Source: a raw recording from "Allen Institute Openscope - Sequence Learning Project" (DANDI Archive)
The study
Head-fixed mice on a running wheel passively watch three 2 s greyscale natural movie clips (A, B, C) while two-photon microscopy images visual cortical areas. Random-order sessions come before and after training on the fixed sequence A-B-C. The study asks whether neurons come to predict a learned sequence.

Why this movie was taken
It is one of many recordings, not chosen for what it shows, from a random-order session 1 min in, with 2 earlier training sessions on record. Awake female mouse 677038, 106 days old, Cux2-CreERT2;Camk2a-tTA;Ai93; lateromedial visual cortex (LM), 167 µm deep. GCaMP6f in upper-layer excitatory neurons brightens when a cell fires. Left: fluorescence. Right: dF/F against each pixel's median in this clip, 0% black to +25% white; flickering speckle is noise. Single plane, 1.19 µm pixels, 142 frames about 0.42 s apart (4 raw frames averaged), 0-59.25 s; motion-corrected, smoothed, fixed contrast. Brief events are blurred. Stimulus onsets (s): C 0.8, 4.8, 18.8, 20.8, 30.8, 52.8, 58.9; A 2.8, 6.8, 14.8, 32.8, 34.8, 44.8, 56.9; B 10.8, 16.8, 22.8, 38.8, 42.8, 46.8, 48.8, 50.8; grey -1.2, 8.8, 12.8, 24.8, 26.8, 28.8, 36.8, 40.8, 54.9. Recorded running speed is 0 cm/s throughout.

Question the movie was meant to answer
Does activity in this field change with the clips or grey screen, and if so, where and when?

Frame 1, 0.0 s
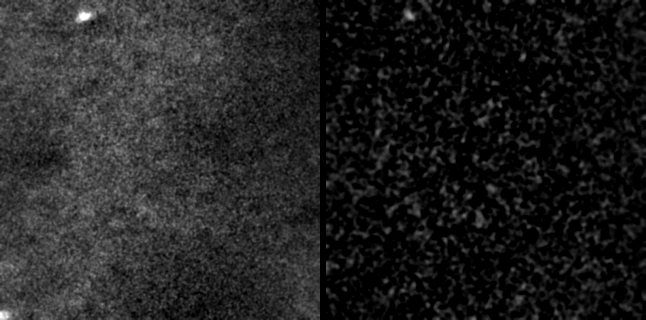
Layer 2/3 excitatory neurons of the lateromedial area (LM) are being watched in an awake, motionless mouse. LM receives much of its visual drive from primary visual cortex, and its pyramidal cells combine that input with local recurrent and top-down signals. When a cell spikes, calcium enters through voltage-gated channels and binds GCaMP6f, which brightens within tens to hundreds of milliseconds and dims over roughly a second. In other recordings, upper-layer cells fire sparsely, each preferring particular features or moments of a movie. The random clip order here tests whether cells respond to the clips or grey screen themselves; comparison with other sessions is needed to say anything about learned prediction.

At this moment the animal faces grey, 0.8 s before clip C, and the population is mostly quiet. Diffuse fluorescence, probably from a dense mesh of dendrites and axons, hides most cell outlines, while darker patches may lie beneath surface vessels. Two compact bodies shine far above this background. The one near the upper edge is also slightly above its own median, so it may be mildly active; the other shows no clear rise, and steady brightness alone could mean high expression or an unhealthy, calcium-loaded cell. Elsewhere, the dF/F is speckle with no convincing cell-shaped transient.

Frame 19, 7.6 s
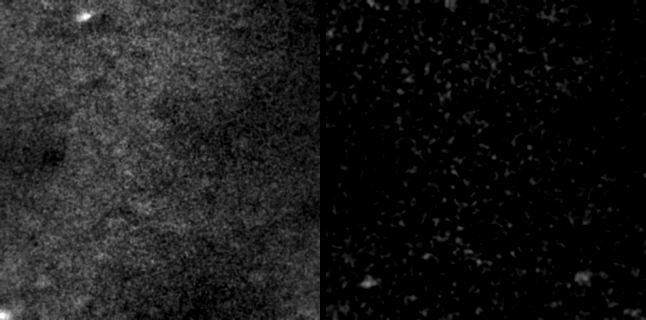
LM is responding sparsely, with small, changing sets of neurons active rather than one group firing together. The bright neuron near the upper edge is already about 14% up as the first C begins (0.8 s), stays up at 1.3 s and is back at its median by about 3 s. That transient shows its calcium still changes, so it is not simply calcium-loaded, but it starts too early to be a clear response to C. At 1.7 s, 0.9 s into C, a neuron below and right of it fires strongly, and late in the clip one farther along the upper edge follows. During A at 3.8 s a central cell and weaker lower-left spots take over.

Such turnover would fit neurons tuned to particular moments of a movie, but repeats do not yet support this. The second C does not bring back the cell active at 1.7 s, and 0.8 s into the second A, at 7.6 s, the central cell is silent while two other lower cells are faintly active. Spontaneous firing remains possible.

Diffuse dF/F rises 2-3% soon after both C onsets and sinks about 3% below median in A. The change is nearly as large over dark, probably vascular, patches as over bright tissue, so stray screen light probably contributes more than neuropil calcium.

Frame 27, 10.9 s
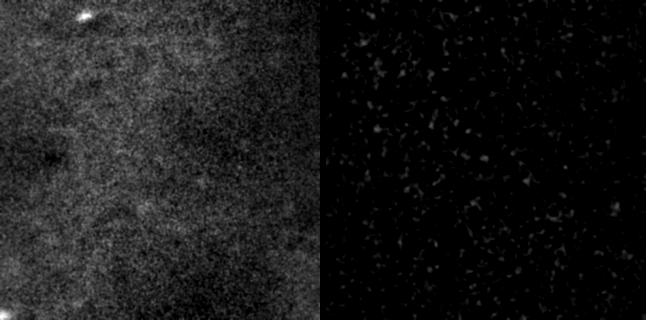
LM's central neuron fires again in A: at 8.0 s, 1.2 s into the clip, it brightens weakly at the spot that lit 1.0 s into the first A. Two matching trials modestly suggest that a feature about a second into A drives it. A lower-left neuron, faint at 7.6 s, strengthens and peaks at 8.4 s, while the other lower cell fades. At 8.8 s a neuron near the dark, probably vascular, patch on the left is active; given GCaMP6f's lag, its spikes probably belong to the end of A.

Firing also continues in grey. A cell at the lower edge, which was weakly active early in A at 7.1 s, brightens 0.4 s into grey; late-A firing, an offset response or chance could explain it. A different left-hand neuron is bright at 9.7 and 10.1 s. It was silent at 9.2 s and is near baseline by 10.5 s, so its brief burst most likely arose during grey.

Diffuse dF/F falls to about 4% below median late in A, then stays within 1% of it through grey. A signal that moves with the clips and flattens on a steady screen fits screen light, neuropil drive or both. By 10.9 s, B has only just begun, too soon to judge a response to it.

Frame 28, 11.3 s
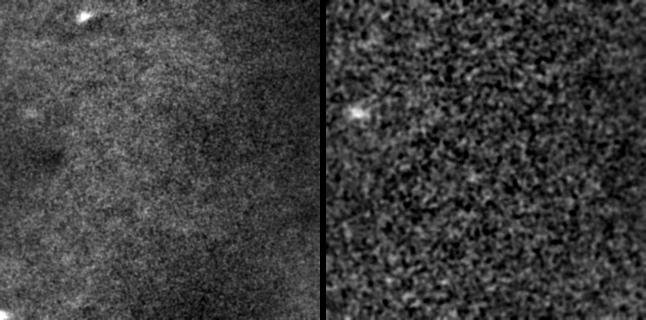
One LM neuron switches on about 0.5 s into the first B clip, while almost no other cell stands out. It lies on the left, above the dark, probably vascular, patch. It was not visible at 10.9 s, but is now a compact, soma-sized spot in both fluorescence and dF/F, about 13% above its surroundings, so a field-wide shift cannot explain it. Spikes early in B, driven by input relayed through primary visual cortex, would fit this delay, but one trial cannot exclude spontaneous firing. A matching rise soon after B returns at 16.8 and 22.8 s would support tuning to B's opening.

Diffuse dF/F jumps from about 2% below median to 5% above it across the whole field, its largest rise so far. Neuropil drive could contribute, but the rise is nearly as large over dark patches as over bright tissue, so a brighter image leaking light into the detector probably accounts for most of it, and the low level at 10.9 s should not be read as neural suppression. Fine tissue structure keeps its place and contrast, which argues against brain movement.

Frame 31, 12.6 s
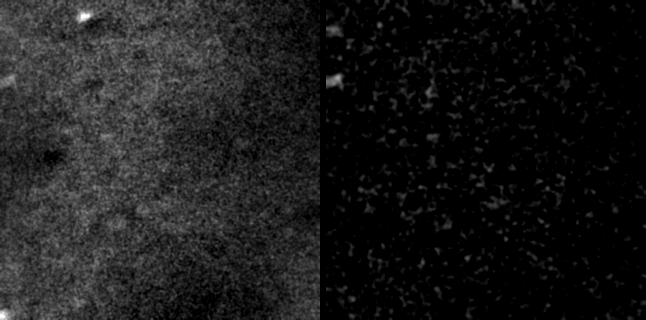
LM's activity passes to other cells as B continues, so firing stays brief and sparse. The left-hand neuron that lit soon after B began is back at background by 11.8 s, as expected if a short burst is followed by GCaMP6f's decay. A spot at the lower edge, probably a cell only partly in view, is bright only at 11.8 s, about 1 s into B. By 12.2 s no cell stands out. At 12.6 s, just before grey, a neuron at the left edge rises in both fluorescence and dF/F, with a weaker spot above it. These could be cells tuned to late B, but later B trials must show the same timing.

Diffuse dF/F stays high through the middle of B, weakens by 12.2 s and falls below median at 12.6 s. The small dark gaps between processes only look crisper then because less light brings less photon noise; their depth and position do not change as a focal shift would require. The plateau and fall therefore follow B itself, through screen light, neuropil or both, and give no reason to doubt the somatic rises.

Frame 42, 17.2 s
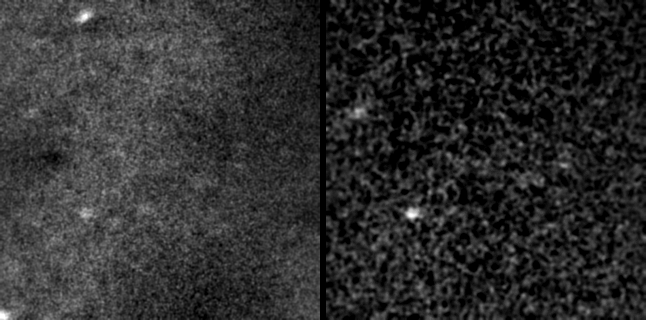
LM's clearest repeated response is to A: at 16.0 s, 1.2 s into this third A, the central neuron brightens about 12%, as it did 1.0 and 1.2 s into the two earlier ones. Three of three trials at matching delay make drive by a feature midway through A likely. B may have a partner: about 0.4 s into the second B, the left-hand neuron above the dark, probably vascular, patch brightens again, weaker than after B's first onset but at the same place and delay. A brighter neuron below that patch also peaks then. It was already faintly up at 16.8 s, so its spikes may have begun at the very end of A, and it did not stand out early in the first B.

Elsewhere firing is sparse. The edge cells from late B were gone by 13.4 s, and grey brought only a weak lower-right spot at 13.9 s. Early A showed a weak spot left of centre at 15.1 s, lost by 15.5 s.

Diffuse dF/F stays within 1% of median in grey, peaks briefly as A begins, sinks to 4% below late in A and rises again in B, repeating the earlier courses of both clips. A focal shift would not be expected to follow the image so closely.

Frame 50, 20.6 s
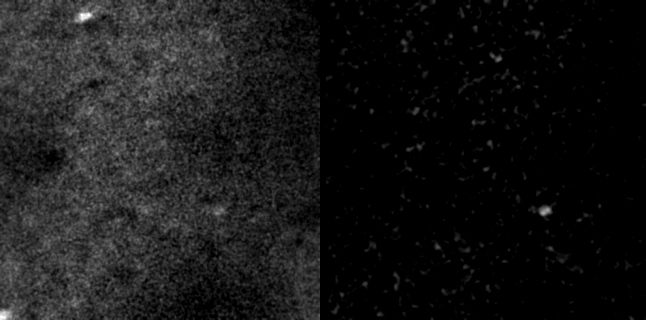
LM's activity keeps passing between small groups of neurons through late B and into C. The left-hand pair active early in B no longer stands out at 17.6 s, but at 18.5 s, late in B, the neuron above the dark patch is active again and weakly persists into C's first 0.1 s. It therefore responds to more than B's opening, or is simply often active, which weakens the opening idea. A neuron along the upper edge also fires strongly at 18.5 s and is gone by 18.9 s.

In C, at 19.8 s, the neuron below and right of the steadily bright body fires again, 0.9 s into the clip, the same delay as in the first C; it missed the second C. A central neuron brightens strongly at the same time, and by 20.2 s a second one just below it joins, perhaps through shared input. The upper of the two lies within a few micrometres of the neuron active in A, so it is either that cell responding to both clips or a close neighbour. By 20.6 s a lower-right neuron takes over.

Diffuse dF/F is high through mid-B, rises again at 19.3 s in early C and falls to 3% below median by the clip's end, as in earlier B and C clips. Screen light probably dominates, so the drop is not suppression.

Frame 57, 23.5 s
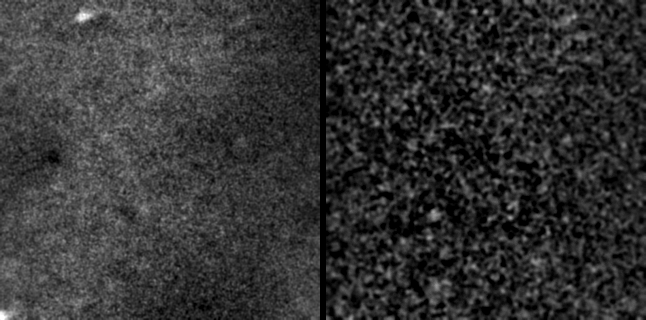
LM repeats part of a sequence across consecutive C clips. In this one the two neighbouring central neurons are active at 21.9 s, about 1.1 s in, now with the lower one strongest, and the lower-right neuron follows at 22.7 s. In the preceding C the central cells came up 0.9-1.4 s in and the lower-right cell at 1.8 s. Neurons tuned to successive movie features would produce this, although the first two C clips lacked the pattern. A weaker left-hand pair joins the central cells only this time, and the upper cell that fired 0.9 s into two earlier C clips stays quiet.

A lower-left neuron is active at 21.0 and 22.7 s, near the end of each C. An upper-left one appears at 21.0 and 23.1 s, just after each ends; with GCaMP6f's lag, late-C spiking could explain both.

In early B, a weak spot appears right of the dark patch at 23.1 s, but the neuron above the patch does not fire, giving no support to opening-B tuning. Diffuse dF/F repeats its earlier course, rising early in C, falling late and climbing in B. That drop could not create the lower-right cell, which brightens against it.

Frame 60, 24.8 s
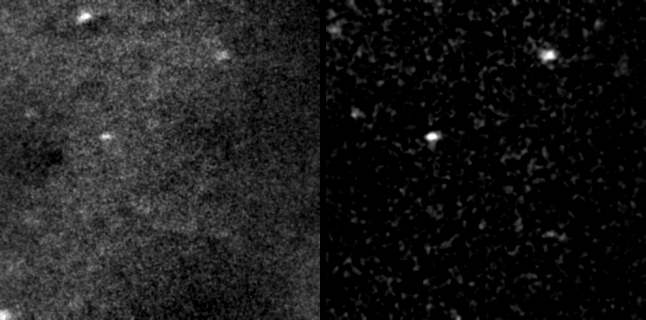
LM is quiet through the middle of this third B, then recruits a few neurons in succession near its end. The left-hand neuron above the dark patch shows no clear rise at 23.5 or 24.0 s, so the opening-B tuning suggested earlier looks unreliable; it is weakly active only at 24.8 s, as the clip ends. A weak lower cell, left of centre, glows from 23.5 to 24.4 s.

At 24.4 s, 1.6 s into B, a neuron just right of the dark patch and another right of centre brighten sharply, by about 27% and 17%. By 24.8 s the first stays bright, the second is gone, and an upper-right neuron has taken over at the place that lit late in the first A. Grey is only starting, so given GCaMP6f's lag these spikes belong to late B. Neither earlier late-B period showed this trio, so spontaneous firing or trial-to-trial variability remains possible. The second cell's quick loss fits a short burst clearing between frames.

Diffuse dF/F is high in mid-B and falls at the clip's end, as in the first two B clips. The course follows B and probably reflects mainly screen light, so the somata that brighten as it falls are real local events.

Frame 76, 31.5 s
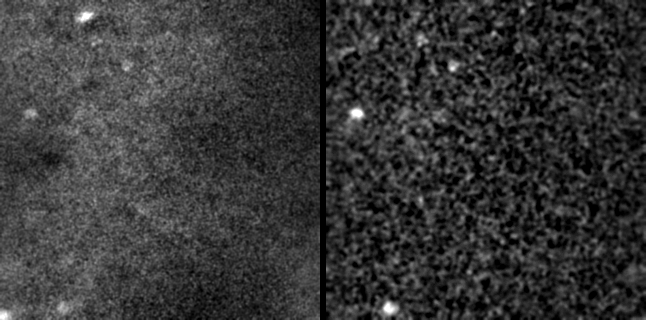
LM falls largely silent during the long grey period, then several neurons become active soon after clip C returns. The upper-right neuron from late B is still bright at 25.2 s, then fades. From 26.1 to 30.3 s no strong somatic transient occurs; only a faint spot at the upper edge appears at 29.4 s and is gone by 30.3 s. At 31.5 s, 0.7 s into C, the left-hand neuron above the dark patch and a lower-left neuron are bright. The upper neuron below and right of the steadily bright body also fires, as it did 0.9 s into the first and third C clips, so drive by a feature in the first half of C is becoming plausible for that cell.

The left-hand cell, active early in two B clips, now fires in C, further weakening the opening-B idea. It is too early to test the central-then-lower-right sequence seen in the last two C clips.

Diffuse dF/F stays mostly within 1% of median through grey, with a small rise at 29.4 s and a slow dip of about 2% afterwards, then reaches 4% in C. The grey changes cannot be image-driven, so internal state or slow tissue movement may cause them; the larger rise in C probably includes much screen light.

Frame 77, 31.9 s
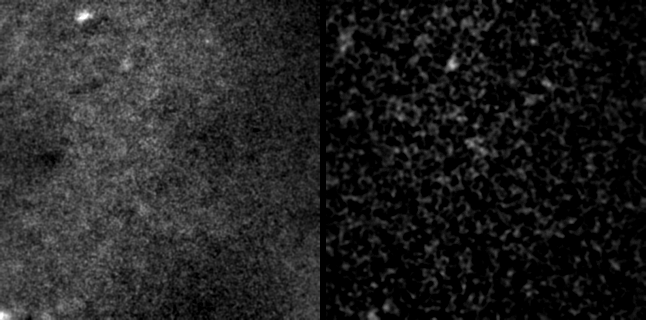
LM's early-C activity is narrowing to one neuron 1.1 s into the clip. The left-hand neuron above the dark patch, strongly active at 31.5 s, is almost at background, and the lower-left cell leaves only weak spots, as expected if brief bursts are followed by GCaMP6f decay. The neuron in the upper field, below and to the right of the steadily bright body, stays about 11% up. It fired near this moment in the first and third C clips and in no A, B or grey period so far, so it is now the best candidate for a C-driven cell, although the second and fourth C failed to recruit it.

Diffuse dF/F has dropped across the field, as it does midway through the earlier C clips. The tissue keeps its fine structure, so the dimming of the other cells need not be blamed on focus.

A faint, irregular patch appears near the centre, perhaps the region where two cells fired strongly at this same phase of the previous C. It barely exceeds the speckle, so the proposed C sequence is at best weakly supported here. The lower-right neuron, its second step, shows nothing yet, but its time in the clip is still to come.

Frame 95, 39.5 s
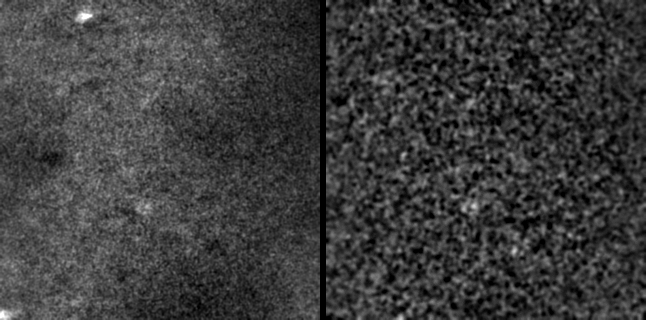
LM's central neuron answers A again: at 33.6 and 34.0 s, 0.8-1.2 s into the clip, it brightens modestly at the same spot as in all three earlier A clips. In the next A it shows no clear rise, so the response is repeatable but not certain. Around it firing keeps changing hands. A lower-left neuron peaks at 32.8 s, carrying late-C calcium, and a lower neuron near the midline follows at 33.2 s. In the second A, at 36.1 s, a neuron up and right of the dark patch and a weak lower-left one fire; the latter also rose 1.0 s into the first A of the recording. A neuron below centre brightens at 37.0 s, just after grey begins.

Grey does not silence LM. At 37.8 s, 1.0 s into grey, the steadily bright neuron rises about 15%, and as it fades at 38.2 s an upper neuron fires strongly. This timing favours spontaneous or internally driven firing over an image response. By 39.5 s, early in B, only a weak spot near the 37.0 s cell stands out, and the left-hand neuron shows no burst.

Diffuse dF/F falls to 4-5% below median late in both A clips, hovers within about 1% in grey and jumps to 5% only after B begins, so it follows the clips.

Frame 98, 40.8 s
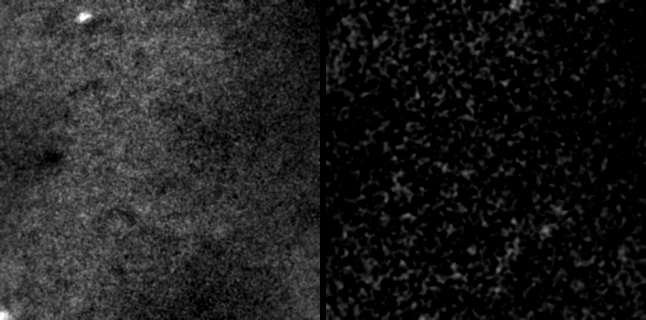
LM's brief activity early in B gives way to a small burst at the upper edge late in the clip. The weak spot below centre has faded by 39.9 s, and no cell stands out then. At 40.3 s, 1.5 s into B, two separate spots, probably neurons, brighten along that edge, right of centre. By 40.8 s one remains faintly and the other is nearly gone, as expected if brief spiking is followed by GCaMP6f decay. Late-B drive is possible, but the upper-edge neuron that fired late in the second B lies some 30 µm away, so it is a different cell, and other B trials did not show these two.

The neuron right of the dark patch, which fired strongly late in the third B, stays silent here. Missing trials are therefore common even for cells that respond strongly once.

Diffuse dF/F is high through mid-B and falls by 40.8 s, repeating the course of the first three B clips. Grey is only starting, so the fall belongs to the end of B. Changing image brightness reaching the detector probably explains most of it, with neuropil calcium possibly adding to it, and no focal shift is needed.

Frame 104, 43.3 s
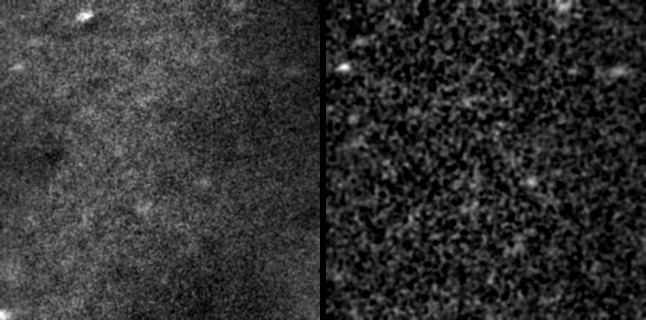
LM's most visible activity passes from the steadily bright neuron during grey to several scattered cells soon after B returns. The bright neuron rises about 9-10% at 41.2 and 41.6 s, 0.4-0.8 s into grey, fades at 42.0 s and is back near its median by 42.4 s. Its rise stands out against an unchanged field, so brightening of the whole field cannot explain it. Late-B spiking, an offset response or spontaneous firing could all produce it; its earlier grey rise came at 37.8 s, 1.0 s into that grey.

At 43.3 s, 0.5 s into B, an upper-left neuron brightens sharply, with weaker spots at the upper edge, upper right, right of centre and a little above and to the right of the upper-left cell. None stood out at 42.9 s. Visual drive fits this delay. The upper-left cell is not the one above the dark patch, which stays silent, so it does not rescue that cell's opening-B tuning.

Diffuse dF/F also jumps about 4.5% within that step, as it does early in every B so far. A rise that recurs with one clip, uniformly over dark and bright tissue, points to screen light with perhaps some neuropil drive. It cannot produce compact somata.

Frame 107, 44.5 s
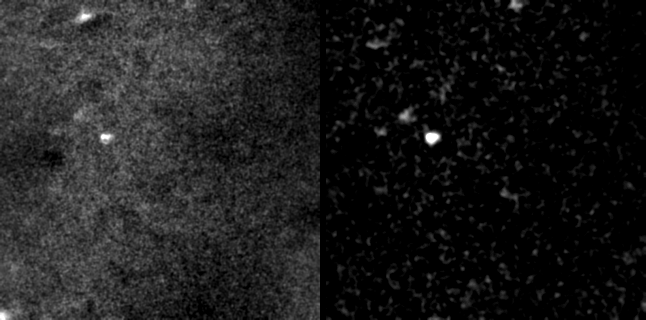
LM's early-B firing dies away and different neurons take over late in the clip. The upper-left cell seen at 43.3 s is almost at background by 43.7 s, when no other cell stands out. At 44.1 s, 1.3 s into B, a neuron below and left of the steadily bright body brightens strongly, with a weaker one above and right of the dark patch. By 44.5 s the first leaves only a trace, the weaker one persists, and a neuron just below and right of it becomes intensely bright, about 34% up. One of the upper-edge spots that lit 1.5 s into the previous B brightens again too.

The intense neuron sits exactly where one fired 1.6 s into the third B, right of the dark patch, so it is almost certainly the same cell. Late-B drive is plausible, and the upper-edge cell supports it, but the intense neuron did not stand out late in the fourth B.

Diffuse dF/F holds about 3% up until 44.1 s, then falls before the clip ends, as in earlier B clips. The new cell rises against that drop, so a field-wide change cannot explain it. The first cell's fall within one frame fits a short burst clearing from GCaMP6f.

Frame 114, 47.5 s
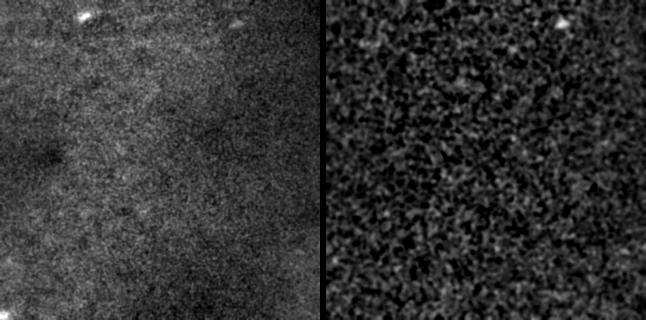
LM's central neuron fires in A once more, brightening about 14% at 45.8 s, 1.0 s into the clip. That makes five of the six A clips so far, always 0.8-1.4 s in, while no B or grey period recruits it; the only other activity there came in two C clips. The left-hand neuron above the dark patch fires with it. At 46.2 s the neuron right of the dark patch, intense late in the last B and gone by 45.0 s, brightens again, along with the lower-right neuron that fired late in two C clips. Neither of these is therefore selective for one clip. A lower-left cell is active alone at 45.4 s.

Early B recruits others: at 47.1 s a neuron below the dark patch and an upper-left one, then at 47.5 s an upper-right one as both fade. The cell below the patch also fired early in the second B, and the upper-left spot glowed weakly at the same place early in the last B, so partial repetition is possible.

Diffuse dF/F bottoms out at 46.6 s, late in A, then climbs steeply after B begins, the usual course for both clips. The somata that vanish within a frame can be explained by short bursts clearing from GCaMP6f, without a focal shift.

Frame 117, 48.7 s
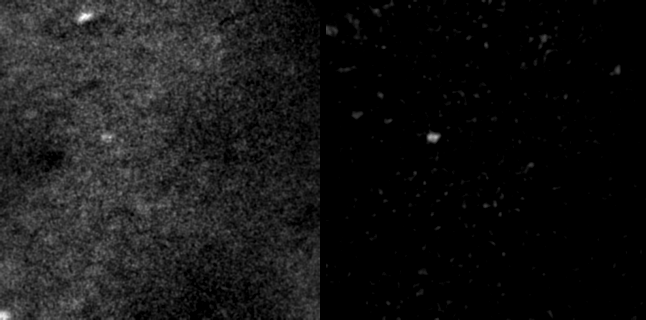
LM repeats part of a late-B firing pattern here. The upper-right neuron is at background by 47.9 s, when no cell stands out. At 48.3 s, 1.5 s into B, the neuron right of the dark patch and another right of centre brighten. By 48.7 s the first persists while the second is lost, with perhaps a faint upper-right spot. The third B showed the same two positions at 1.6 s, with the same one outlasting the other, and the first cell also fired late in the fifth B. The second has not fired in any A, C or grey period so far, so it may be the more B-selective of the two; the first also fired late in A. A feature late in B could drive both by way of primary visual cortex, with missing trials reflecting variability.

Diffuse dF/F falls just before B repeats, as at the end of every earlier B. The two somata brighten before the main drop and at places unchanged from the third B, which fits repeated firing of the same cells rather than tissue moving in and out of focus.

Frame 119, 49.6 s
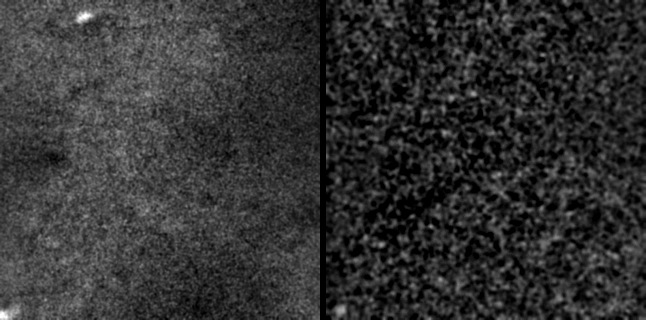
LM again recruits an upper-left neuron just after B begins, giving the best-repeated early-B response so far. It is bright in both fluorescence and dF/F at 49.2 s, 0.4 s into the clip, with weaker upper-right spots, and gone by 49.6 s, when no scattered soma stands out. The same spot fired 0.3 s into the previous B and glowed weakly 0.5 s into the one before, beside a brighter neighbour. It was silent early in the first four B clips, yet nothing comparable has appeared there in A, C or grey, so drive by B's opening is plausible, with a response that has grown or become more reliable by chance. The upper-left rises at 21.0 and 23.1 s came from a separate neuron about 20 µm away and do not count against it. The late-B neuron right of the dark patch has fallen silent.

Diffuse dF/F climbs across the field in both steps after onset, the usual course for B. Since it probably reflects mainly screen light, and the tissue does not move, the upper-left cell's rise and loss are best read as a short burst of spikes.

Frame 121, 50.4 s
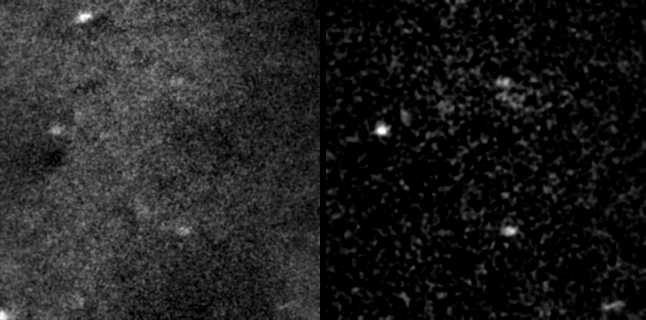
LM recruits a different set of neurons late in this B, so the late-B pattern of the previous clip is not simply replayed. At 50.0 s no soma stands out clearly; by 50.4 s, 1.6 s into the clip, the neuron directly above the dark patch and one below and just right of centre are bright in both fluorescence and dF/F. A weaker spot appears in the upper field right of centre, with fainter ones above and right of the patch and near the lower-right corner. The cell directly above the patch is new: the one that fired at 11.3, 17.2, 18.5 and 31.5 s lies about 35 µm up and to the left. The neuron right of the patch, active late in the previous B, shows no clear burst.

LM thus gives strong but mostly non-overlapping late-B firing from trial to trial, as if each pass through the clip recruits a variable subset of the cells it can drive.

Diffuse dF/F falls in the same step, as at the end of earlier B clips. The two strong cells rise against that drop, so they are local events, although 0.4 s frames cannot show whether they spiked together.

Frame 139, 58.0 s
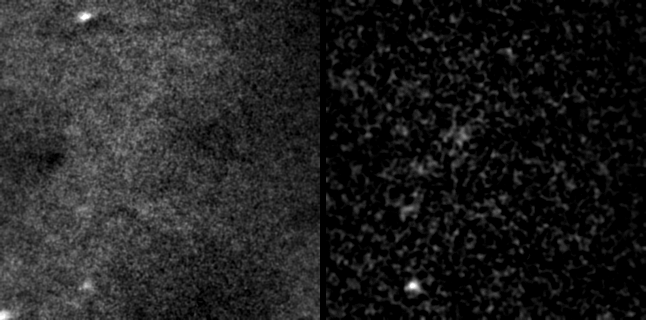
LM stays sparse to the end of the clip: one neuron fires very strongly in C, grey is quiet, and a lower-left neuron fires during A. At 51.7 s, 0.9 s into B, only a left-edge cell stands out. Weak upper-left spots at 52.9 s come 0.1 s into C, so they probably carry late-B calcium.

From 53.8 to 54.6 s, 1.0-1.8 s into C, a neuron up and right of the dark patch is intense, peaking near 42%, the largest transient in the recording; it lies beside the cell active at 50.4 s. At 54.6 s the lower-left neuron that fired late in the previous C glows again. The central cells are missing, so the proposed C sequence is unreliable.

No soma stands out from 55.0 to 56.7 s, in grey. At 58.0 s, 1.1 s into A, a different lower-left neuron is bright, at the place that rose 1.0 s into the first A and 1.3 s into the fifth, so A drive is plausible for this cell. A weak central patch lies about 20 µm from the usual A-responsive neuron, which does not clearly fire this time.

Diffuse dF/F falls as B ends, rises and falls with C, and sits about 2% low in grey. Faint tissue detail also loses contrast then, so a quieter neuropil may contribute, though slow movement is possible.

